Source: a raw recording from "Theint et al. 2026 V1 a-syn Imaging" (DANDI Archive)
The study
Lewy body dementias involve alpha-synuclein aggregates in cortical neurons and impaired visual perception. The authors inject primary visual cortex (V1) of Thy1-jRGECO1a mice with alpha-synuclein pre-formed fibrils, which seed aggregates, or a control solution, and image the awake mice through a cranial window over the following months.

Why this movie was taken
It is one of many recordings of spontaneous and visually evoked activity, not chosen for its content. This awake, head-fixed mouse faces a black screen, 1 month after injection; which injection it got is not stated. Upper layers of V1, two-photon, one plane. jRGECO1a (shown in grey) brightens in neurons and their processes when they fire; it does not report aggregates. Left: fluorescence. Right: rise above baseline (dF/F against each pixel's 30th percentile in this clip), black 0% to white +91%; its faint flickering grain is photon noise. Pixels 1.1 µm, each panel about 0.41 mm wide. 150 frames, 0.4 s apart, 0 to 59.6 s, each the average of 4 raw frames (10 Hz), from the middle of a longer recording. Sideways motion was aligned; motion in depth remains; bleaching is not corrected. No stimulus times apply.

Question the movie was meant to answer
Which neurons and processes in this field are active without visual stimulation, when, and how often, for comparison between fibril and control mice?

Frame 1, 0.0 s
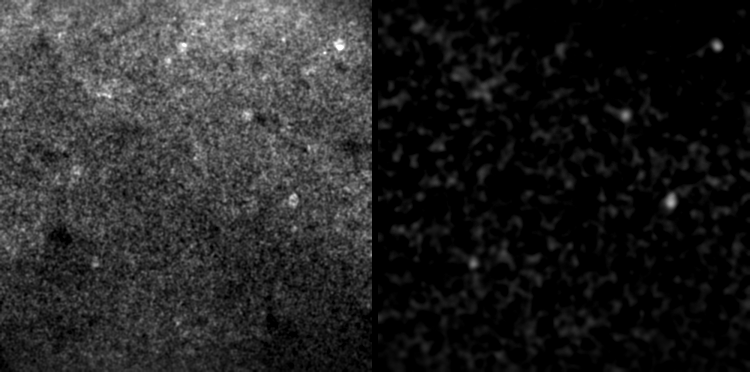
This is upper-layer V1 in an awake mouse, where excitatory neurons sit in a dense felt of dendrites and axons, the neuropil. In Thy1 lines the indicator is carried mainly by pyramidal cells. When one fires, voltage-gated channels admit calcium, and jRGECO1a binds it and brightens. In V1 of other Thy1-jRGECO1a mice the signal halves about 0.11–0.18 s after a visual response (PMC6181368), so each 0.4 s frame mostly reports spiking within that frame, and a signal that lasts several frames implies continued spiking. With only a black screen to see, activity should come mostly from recurrent cortical input, thalamus and changes in arousal or movement. The experiment asks whether seeded alpha-synuclein aggregates alter that ongoing activity; this clip alone cannot say, since the injection is not stated.

At the start, firing is sparse. Four compact, well-separated spots stand above their baselines, and at roughly 10–15 µm they fit cell bodies. One, cell A, is ring-like in raw fluorescence, as expected because the indicator is kept out of the nucleus. They may have begun firing before the clip opened. Most of the neuropil is near baseline, with one faint, diffuse patch that could be weak local process activity or noise. The dark gaps in the raw fluorescence are probably blood vessels or unlabelled cell bodies.

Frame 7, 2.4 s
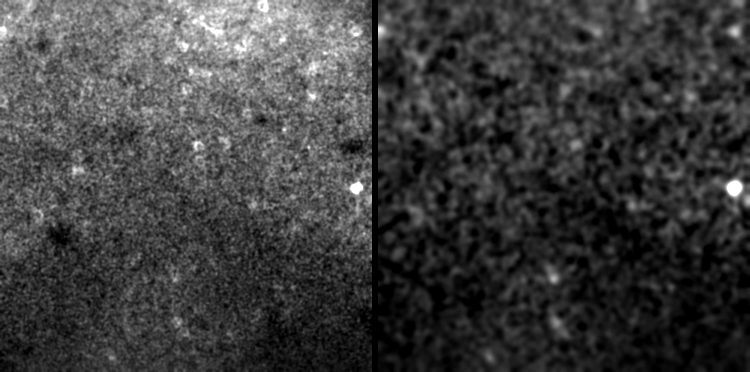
Firing passes from one small set of neurons to another, and at 2.4 s the whole field brightens. Three of the opening four cells, cell A among them, fade by 0.4 s, while the fourth brightens again at 0.8 s, probably with fresh spikes, and fades by 1.6 s. Two other neurons light up at 0.4–0.8 s, with a modest rise in the neuropil. The network then goes nearly silent at 1.2–1.6 s. Fading within a frame is normal for this fast indicator once spiking stops.

From 1.6 s, a neuron about 30 µm from one of those brief responders climbs past the top of the dF/F scale within 0.4 s and stays there, which implies sustained spiking. By 2.4 s several other somata are active, some strongly, and the neuropil has risen widely. Shared input or an arousal change could recruit cells and processes together. However, resting structures brighten in about the same proportion as the neuropil, so an overall brightness change, for instance as the animal moves, would look similar.

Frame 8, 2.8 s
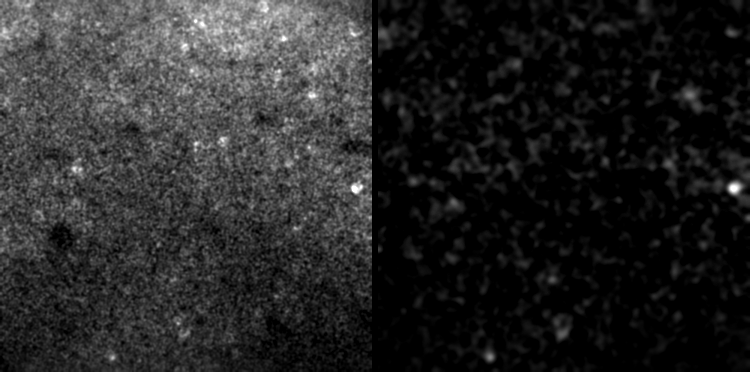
The field-wide rise lasts a single frame, while the burst-firing neuron fires on. Within 0.4 s the neuropil falls back to near baseline, but the burst cell's excess over its immediate surroundings is only about 6% lower than at 2.4 s. Its smaller saturated core therefore mostly reflects the dimmer background, and its spiking has probably continued for more than a second.

The neuropil could fall this fast, since the calcium signal in these mice halves within about 0.2 s once input stops. Somata and vessels keep much the same fine pattern across the two frames and dim in proportion with the neuropil. That gives no support for a lasting change of depth, but it does not separate a brief shared input from an overall brightness change. Because the burst cell holds while the field falls, its firing is at least not part of the field-wide event.

Near the centre of the field, one ring-like soma fades while its neighbour about 30 µm away, the central soma, begins to brighten, so firing is shifting between individual cells.

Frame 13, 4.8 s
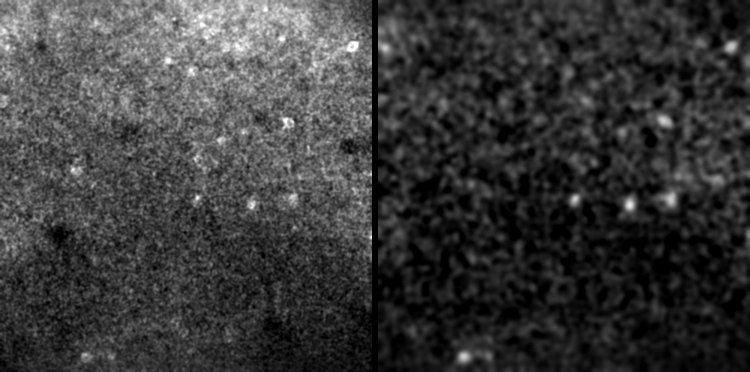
Firing moves to new neurons as the old burst ends, and one of the opening cells fires again. The burst-firing cell dims by 3.2 s and is almost back to its surroundings by 3.6–4.0 s, as its spiking stops and calcium is cleared. The central soma is brightest at 3.2–3.6 s and fades by 4.4 s. Cell A, one of the four active at the start, then brightens together with a soma about 85 µm away: both stand out at 4.0 s and pass the top of the dF/F scale at 4.4 s, probably through repeated spiking driven by shared input, although chance overlap is possible. Raw fluorescence shows rings around dark nuclei, supporting cell bodies.

By 4.8 s both have fallen well below their peaks, while two more somata light up in a row with cell A, roughly 45 and 60 µm from it, and others respond far away. The neuropil rises across the field over three successive frames from 4.0 s. A gradual build-up fits weak, widespread input, perhaps arousal-related, better than the one-frame rise at 2.4 s did, but a brightness change from movement could contribute.

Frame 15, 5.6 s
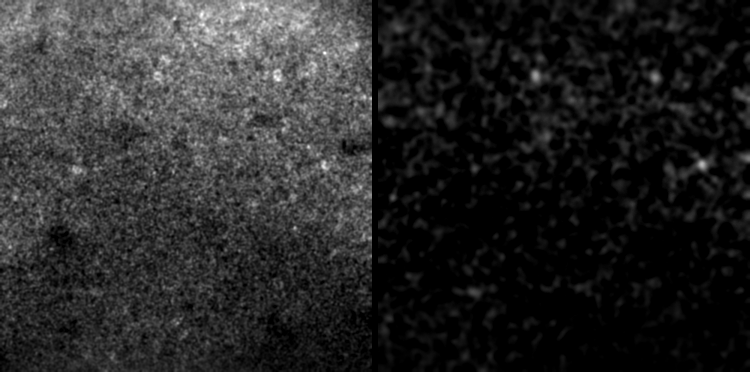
The second episode of widespread activity ends abruptly, and here tissue movement is well supported. At 5.2 s the row of three somata is already fading, fitting calcium clearance after brief firing, while a soma near the field's edge stays strong. Several others newly brighten, one in the far corner to the top of the dF/F scale, so recruitment is still spreading to new cells. A thin streak roughly 90 µm long also lights up. It is probably a dendrite or axon lying in the plane, though a dark line beside it could make it the border of a small vessel.

By 5.6 s the neuropil is near baseline and those cells and the streak are gone. The fine pattern of the tissue also weakens and matches the previous frame poorly. In raw fluorescence one ring fades while another ring-shaped soma and a dark gap, possibly a vessel, emerge. The new ring is bright but only modestly above its baseline, suggesting it returned to focus more than it fired. Movement in depth therefore contributes, although an end of firing could also dim these cells within a frame and one resting soma remains visible throughout. Movement-linked arousal could still add real activity.

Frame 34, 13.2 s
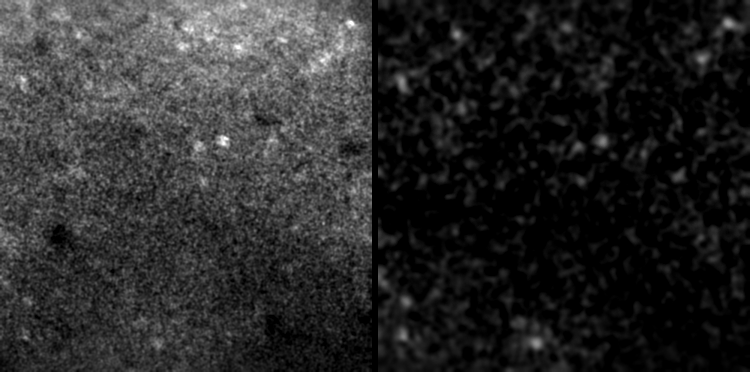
After a lull, a new set of widely spaced neurons fires, with some spiking sustained over seconds. At 6.8 s only a few spots and the elongated process are raised. The early burst-firing cell fires again briefly at 8.4 s, then at 8.8 s the whole field drops below baseline for one frame, deeper than any earlier silence. Weak signals return at 9.6 s, and one soma is saturated at 10.4 s. By 10.8 s three somata, about 200–370 µm apart, are strongly active. All three remain high to 11.6 s and are dimmer at 12.0 s, when another cell joins.

At 12.4–12.8 s one of the three strengthens again and two further somata become strongly active, so this is a hand-over rather than one fading group. By 13.2 s most are weak. Because the indicator clears within a frame, signals lasting 1–2 s at fixed positions imply continued spiking; shared input could have recruited the group, but chance is possible.

Two neighbouring somata are bright at 13.2 s. One is the central soma, whose brightness over its surroundings has roughly tripled since 10.4 s. It is probably firing repeatedly, though a slow depth change could help.

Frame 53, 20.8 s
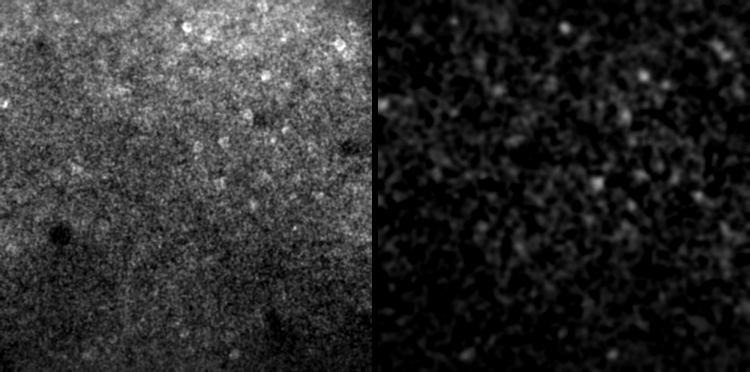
A dense episode of firing recruits neurons across the field, then hands over to other cells and fades. At 14.4 s a cluster of three somata, about 30–50 µm apart, lights up with three others farther away, while the neuropil rises modestly, which fits shared input. One of the cluster is the central soma: at 14.0–14.4 s it is about 50% above baseline, so it fires here rather than merely resting bright, and it stays raised to about 17 s.

Cells then diverge. One cluster member falls back by 15.6 s while another stays strong before dimming at 16.8 s. A soma about 170 µm from the cluster stays raised from 14.0 to 19.2 s, often saturated, the longest bout so far, which implies repeated spiking for some 5 s. Another distant soma peaks at 15.6 s and again at 16.8–17.2 s with a dip between, so it fires in separate bursts. At 18.4 s that soma is weak, but its neighbour about 20 µm away is saturated, as is another cell at the field's edge. Such different timing in adjacent cells that are visible together favours cell-specific firing. By 20.8 s only weak, scattered signals remain, while several resting rings stay visible.

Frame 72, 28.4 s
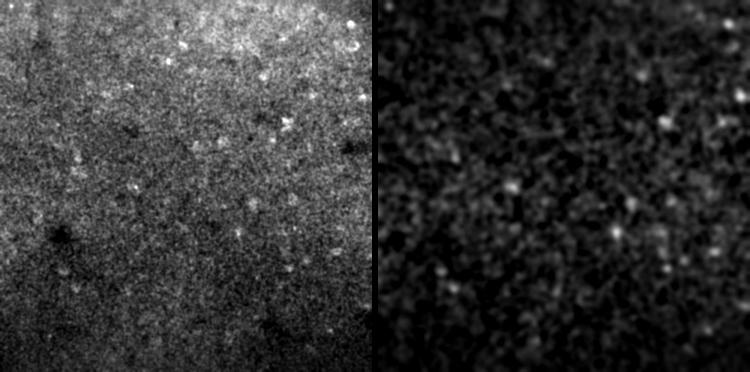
Two episodes of firing follow, each lasting seconds, with a short lull between. The central soma brightens from 21.6 s, saturates at 22.8 s and is still strong at 23.2 s. At that moment one of its 14.4 s partners saturates and the soma that fired for 5 s earlier is strong again. The neuropil is widely raised at 22.8 and 23.6 s, which fits shared input. By 24.8 s nearly all are weak.

A second episode then builds. At 26.0 s, two somata about 325 µm apart, cells B and C, are strongly active. Both are at or near saturation from 26.4 to 27.2 s, which implies sustained spiking in each and suggests input shared across the field. C drops out by 27.6 s, while B stays saturated beside a neighbour about 27 µm away that had joined at 27.2 s. By 28.4 s B is faint and other scattered cells are moderately raised.

The neuropil stays raised from 26.4 to 28.4 s, clearest at 27.2 s in a diffuse patch. So gradual a rise alongside sustained somatic firing fits real input to many processes. A short process at the field's edge lights up at 21.6–22.4 s and again at 26.4–27.6 s, so it too is active in repeated bouts.

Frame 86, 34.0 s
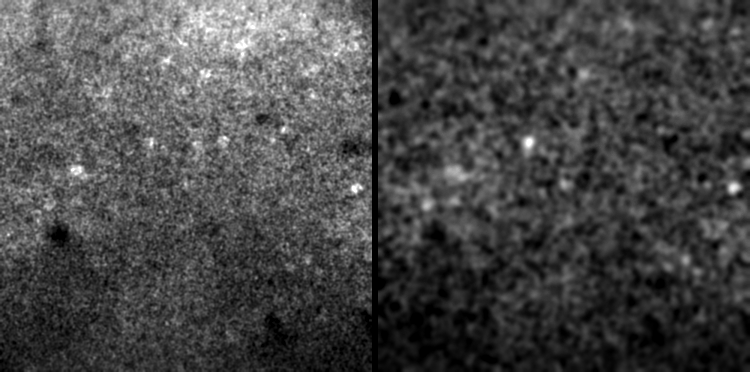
V1 firing continues in brief, sparse episodes, and several neurons now clearly return. The 28.4 s group is mostly weak by 29.2 s. At 30.4 s one soma is saturated: cell B, which fired at 26–28 s. Two others, about 50 µm apart and far from it, are strongly active with a neuropil rise, so shared input is possible. By 31.2 s one of the pair remains as a weak spot while a different soma is active, and another saturates briefly at 31.6 s.

A cell active at 29.6–30.4 s falls to baseline by 31.2–32.0 s, then is strong at 33.2 s, probably through a second bout of spiking. Cell B saturates again at 32.8 s. Because the same positions light up after silent gaps, individual cells can be followed, and these few are firing repeatedly within seconds.

By 34.0 s those cells are weaker, two other somata are strongly active, one of them the burst-firing cell from the opening seconds, and the neuropil has risen more than at any time so far. Broad synaptic or arousal-related input could do this, but so could an overall brightness change. The long-visible resting soma also brightens beyond its surroundings.

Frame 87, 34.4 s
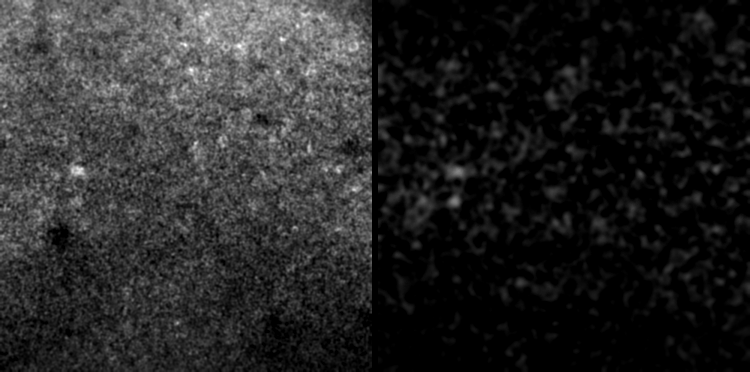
The widespread activity at 34.0 s does not last: within one 0.4 s frame the neuropil falls to near baseline across the field and both strongly active somata lose their dF/F signal. With a half-decay below 0.2 s in such mice, calcium from a brief burst and a brief shared input could both clear this fast. Fine tissue detail is as sharp as before and the field's corners do not darken relative to the rest, so a shift in depth is not supported at this moment. Resting structures dim in proportion with the neuropil, however, so part of the event may be an overall brightness change rather than synaptic activity.

The long-visible resting soma goes against the trend: its excess over its surroundings is higher than before and it is about 40% above baseline. A second soma about 35 µm away also rises relative to its surroundings. Both have probably begun or continued to spike while the field fell, which again separates somatic firing from the field-wide signal.

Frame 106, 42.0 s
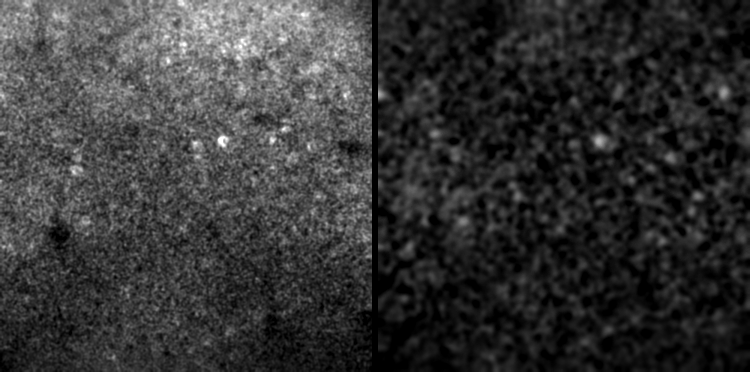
V1 fires as a small recurring group, then single neurons take turns. From 35.2 to 36.4 s cell C at the field's edge is strongly active and at times saturated, showing a ring around a dark nucleus, and cells A and B join it; at 36.0 s all three are saturated with at least one other soma. A and B lie about 70 µm apart and C more than 300 µm from both. B and C also fired together at 26–27 s, so shared input to this scattered set is a better explanation than chance, though not proven. By 36.8 s all are weak and a different soma is active.

One neuron is then raised from 37.2 to 38.8 s, strongest at 38.0–38.4 s, which implies continued rather than single spikes; A and B are briefly active again at 38.0 s.

At 40.8 s two spots about 15 µm apart light up beside a faint, thin, bent process, possibly a dendrite. The central soma brightens in separate frames at 40.0, 40.8 and 42.0 s and drops between, which fits brief spikes but could include small focus changes. The neuropil rises modestly at 42.0 s, fitting weak widespread input or an overall brightness change.

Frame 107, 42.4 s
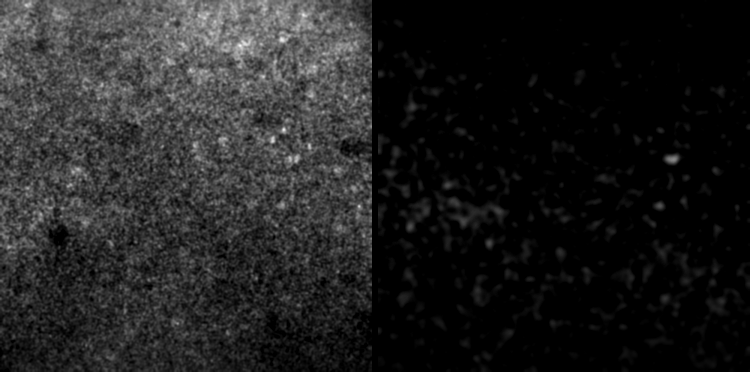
Another field-wide rise ends within one 0.4 s frame: neuropil falls below its usual level and the central soma loses its dF/F signal. The indicator in these mice can dim this fast once spiking stops. Somata and vessels keep their fine detail, and no corner darkens in a way that would show the tissue tilting or shifting, so a loss of focus is not supported. The whole field does dim in proportion, resting structures included, which an overall brightness change would produce. The central soma falls much further than its surroundings, so its 42.0 s signal was probably brief spiking rather than part of the field-wide rise, although local refocusing cannot be excluded.

One cell goes against the trend. A soma about 80 µm from the central one, weakly raised at 42.0 s, is now the strongest signal and has nearly doubled its excess over its surroundings, probably through fresh spiking. A second spot is weakly raised, and a diffuse neuropil patch remains slightly above baseline, too weak to call local input.

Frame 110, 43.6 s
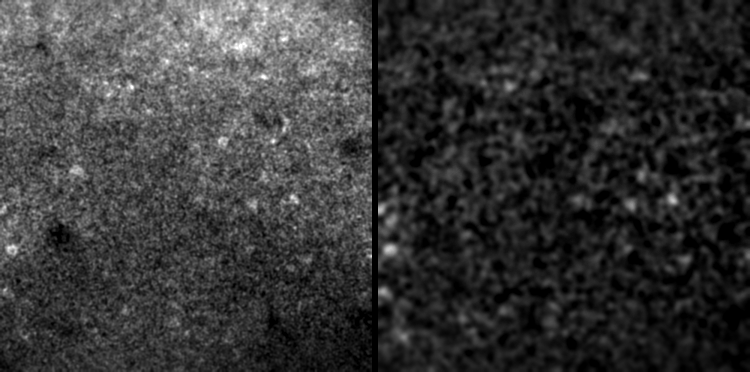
Another field-wide rise is building, and familiar neurons fire with it. Between 42.4 and 43.6 s the neuropil brightens step by step over successive frames, which fits broad weak input to many processes better than an abrupt brightness change would. The tissue's fine pattern stays the same.

Several somata join by 43.6 s. Cell C, at the field's edge, sharpens from a diffuse glow into a bright ring, with others raised along the same edge. More than 300 µm away, cell A brightens too, with a soma about 45 µm from it that also lit up beside it at 4.8 s. C and A were active together at 36.0 s, so their return together strengthens the idea of shared input, though focus changes could still add to it.

The central soma brightens at 42.8 s, drops by 43.2 s and is modestly raised at 43.6 s. Such single-frame changes are within what brief spiking can produce with this fast indicator, though refocusing remains possible. The soma strongest at 42.4 s is gone 0.4 s later, as expected after a short burst.

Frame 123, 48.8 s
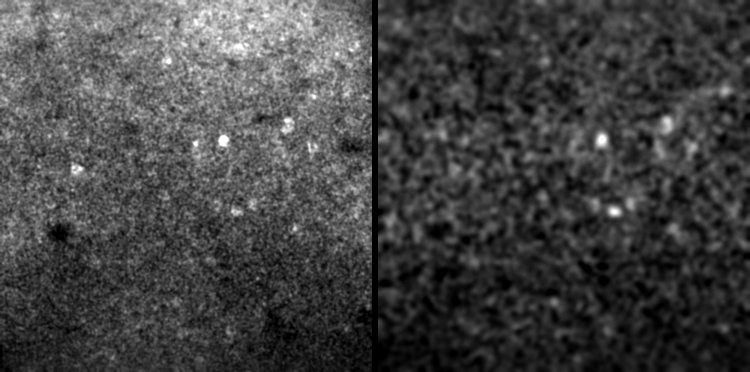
V1 passes through another lull, then different neurons fire in turn, ending with a strong burst in the central soma. The rise at 43.6 s is mostly gone by 44.4 s, and almost no cell is raised at 45.2 s. At 46.4 s the neuropil brightens in patches across the middle of the field around one strongly active soma, which also fired at 14–17 and 23 s, while the long-visible resting soma rises to its brightest so far. The active soma weakens at 46.8 s as another near the field's edge fires, and both are gone by 47.2 s. The soma active at 37–39 s saturates at 48.0 s, is still strong at 48.4 s and has faded by 48.8 s, so it too repeats.

At 48.8 s the central soma saturates, as it did at 22.8 s, and so does a cell about 80 µm away with two weaker close neighbours; the soma that fired beside cell A at 4.4 s also rises. Calcium entry from repeated spiking is the likeliest cause for the central cell. A faint streak beside it may be its dendrite. The neuropil rises too, fitting shared input, but an overall brightness change could add to it.

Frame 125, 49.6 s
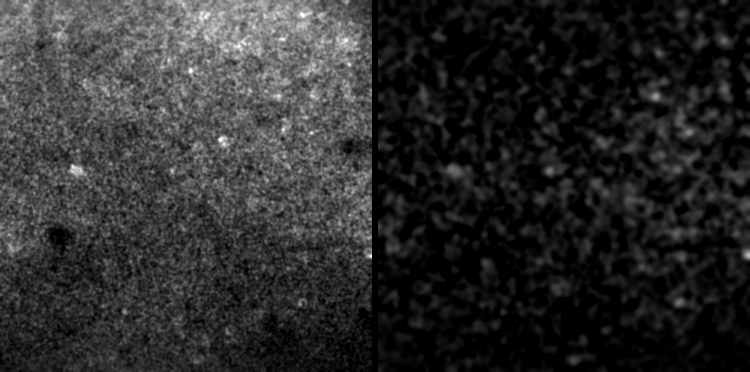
The central soma holds its burst while the activity around it collapses, then weakens without falling silent. At 49.2 s it is still saturated although the neuropil has dropped, so its rise is not simply part of the field-wide brightening, which supports repeated spiking. The saturated cell about 80 µm away is already gone, with only one close neighbour weakly raised; that fits a burst shorter than a frame or two. A short process about 55 µm from the central soma and two distant somata are briefly raised. The long-visible resting soma also reaches its strongest signal so far, about 55–60% above baseline, so it is firing or has raised calcium rather than simply resting bright.

By 49.6 s the central soma has lost about half of its elevation but remains brighter than in its quiet periods, as expected when spiking slows, since calcium in these mice clears within a frame. The resting soma stays about a third above baseline. A cell at the field's edge is now strongest.

The streak I suggested was the central cell's dendrite vanished while the soma stayed saturated. A thin process may clear calcium sooner, but the link is doubtful.

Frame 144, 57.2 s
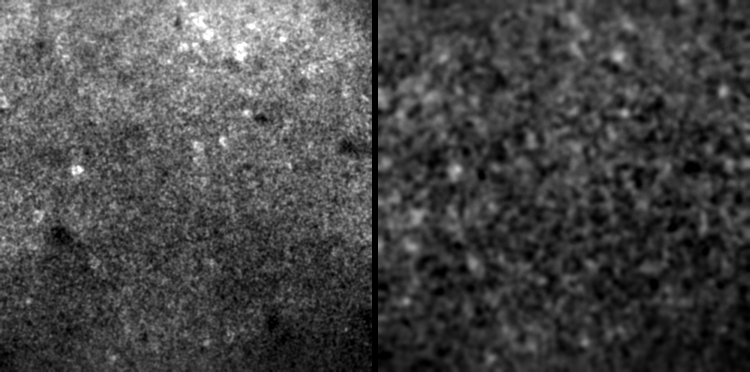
V1 falls to one of its quietest moments, then a recurring group fires before a broad neuropil rise. At 50.8 s the cell at the field's edge is still raised and the central soma is bright again, about 28% above baseline. By 52.0 s almost everything is at or below baseline, and the long-visible resting soma dims too, so part of this silence may be an overall loss of brightness.

Firing resumes at 53.2 s with cell C saturated and cell A strong. At 53.6 s A saturates, with three other somata about 100–240 µm from one another and from it, including the cell that repeated at 30 and 33 s, and little neuropil rise. C leading and A following within 0.4 s, as members of a set active together before, favours shared drive to particular cells over field-wide brightening. By 54.8 s other scattered somata are active, one at the edge saturated, and the neuropil rises modestly; most fades by 56.0 s, after one more soma saturates at 55.2 s.

After another deep drop at 56.4 s, two distant somata fire strongly at 56.8 s. At 57.2 s the neuropil brightens almost everywhere, but no soma saturates. Weak arousal-related input could do this, but resting structures brighten about equally, so an overall brightness change remains as likely.

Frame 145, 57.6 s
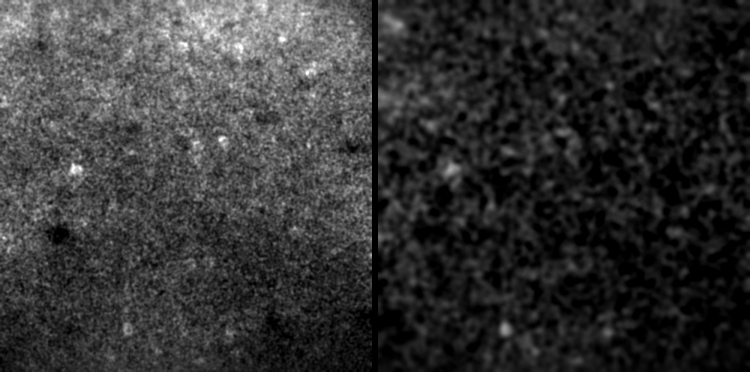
The broad neuropil rise fades by about half within one 0.4 s frame, evenly across the field, and the few brightest somata and short processes lose most of their signal. This is less complete than the falls after 2.4 and 34.0 s. Calcium in these mice clears fast enough for a brief input to end this way. Fine tissue detail is unchanged between the frames and resting structures dim in proportion, so an overall brightness change fits as well, while a shift in depth has no clear support here. The 57.2 s rise therefore stays ambiguous between weak widespread input and a change in brightness.

The long-visible resting soma stays about 40% above baseline, as bright relative to its surroundings as before, so its raised signal does not depend on the field-wide event. About 185 µm from it, a ring-shaped soma newly stands out, with its excess over its surroundings more than doubled in one frame while the background fell. Fresh spiking is the simplest reading, though local refocusing cannot be excluded.

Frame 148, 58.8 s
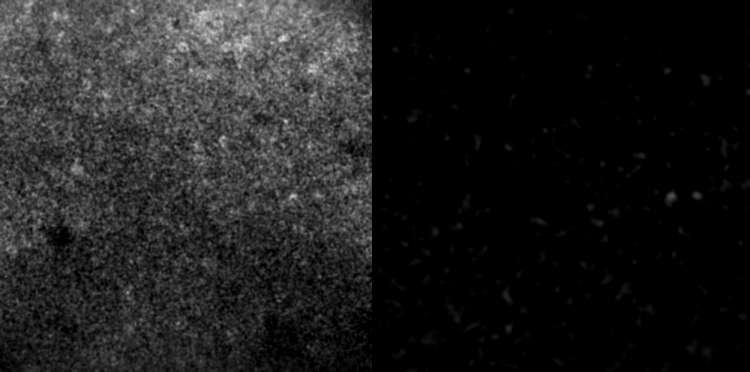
V1 drops to one of its deepest apparent silences, broken by a familiar neuron. At 58.0 s most neuropil lies at or below baseline, and the ring-shaped soma that stood out at 57.6 s is gone, as expected after a burst confined to one frame.

At 58.4 s cell A saturates, the same soma that led at 4.4, 36.0 and 53.6 s, with a weaker response in cell C more than 300 µm away, while the neuropil returns only to near baseline. That contrast favours calcium entry from a burst in particular cells over field-wide brightening. By 58.8 s A has kept about a third of its excess over its surroundings, beside another faint spot about 28 µm away. A fall of that size in 0.4 s is close to the clearance expected for this indicator in such mice, so no movement is needed to explain it.

The resting soma and several other somata dim in raw fluorescence at 58.8 s along with the neuropil. The tissue keeps nearly all of its fine detail, so this silence is better explained by quieter processes, an overall loss of brightness, or both, than by loss of focus.

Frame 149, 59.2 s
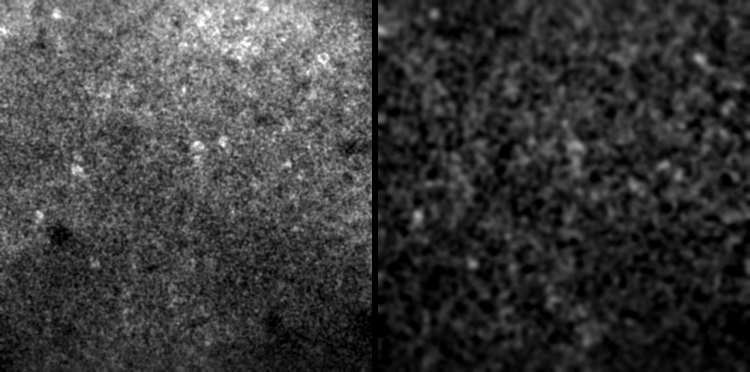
The deep silence lifts within one 0.4 s frame: neuropil rises above baseline across nearly the whole field, but no neuron saturates. Many somata brighten together as rings or bright spots, including the long-visible resting cell, which is again about a third above baseline. The tissue's fine pattern matches that of the silent frame, and structures brighten roughly in proportion to the neuropil. That fits widespread weak input or an overall gain in brightness; it does not show the tissue returning to a different depth.

Three cells rise well beyond their surroundings and have probably spiked briefly: a soma about 65 µm from the resting cell, a ring-shaped cell near the field's edge, and a mid-field soma with a short streak alongside, possibly a process. Local refocusing remains possible for each.

Cell A and its neighbour, active at 58.4 s, no longer stand out, as calcium clearance would predict.

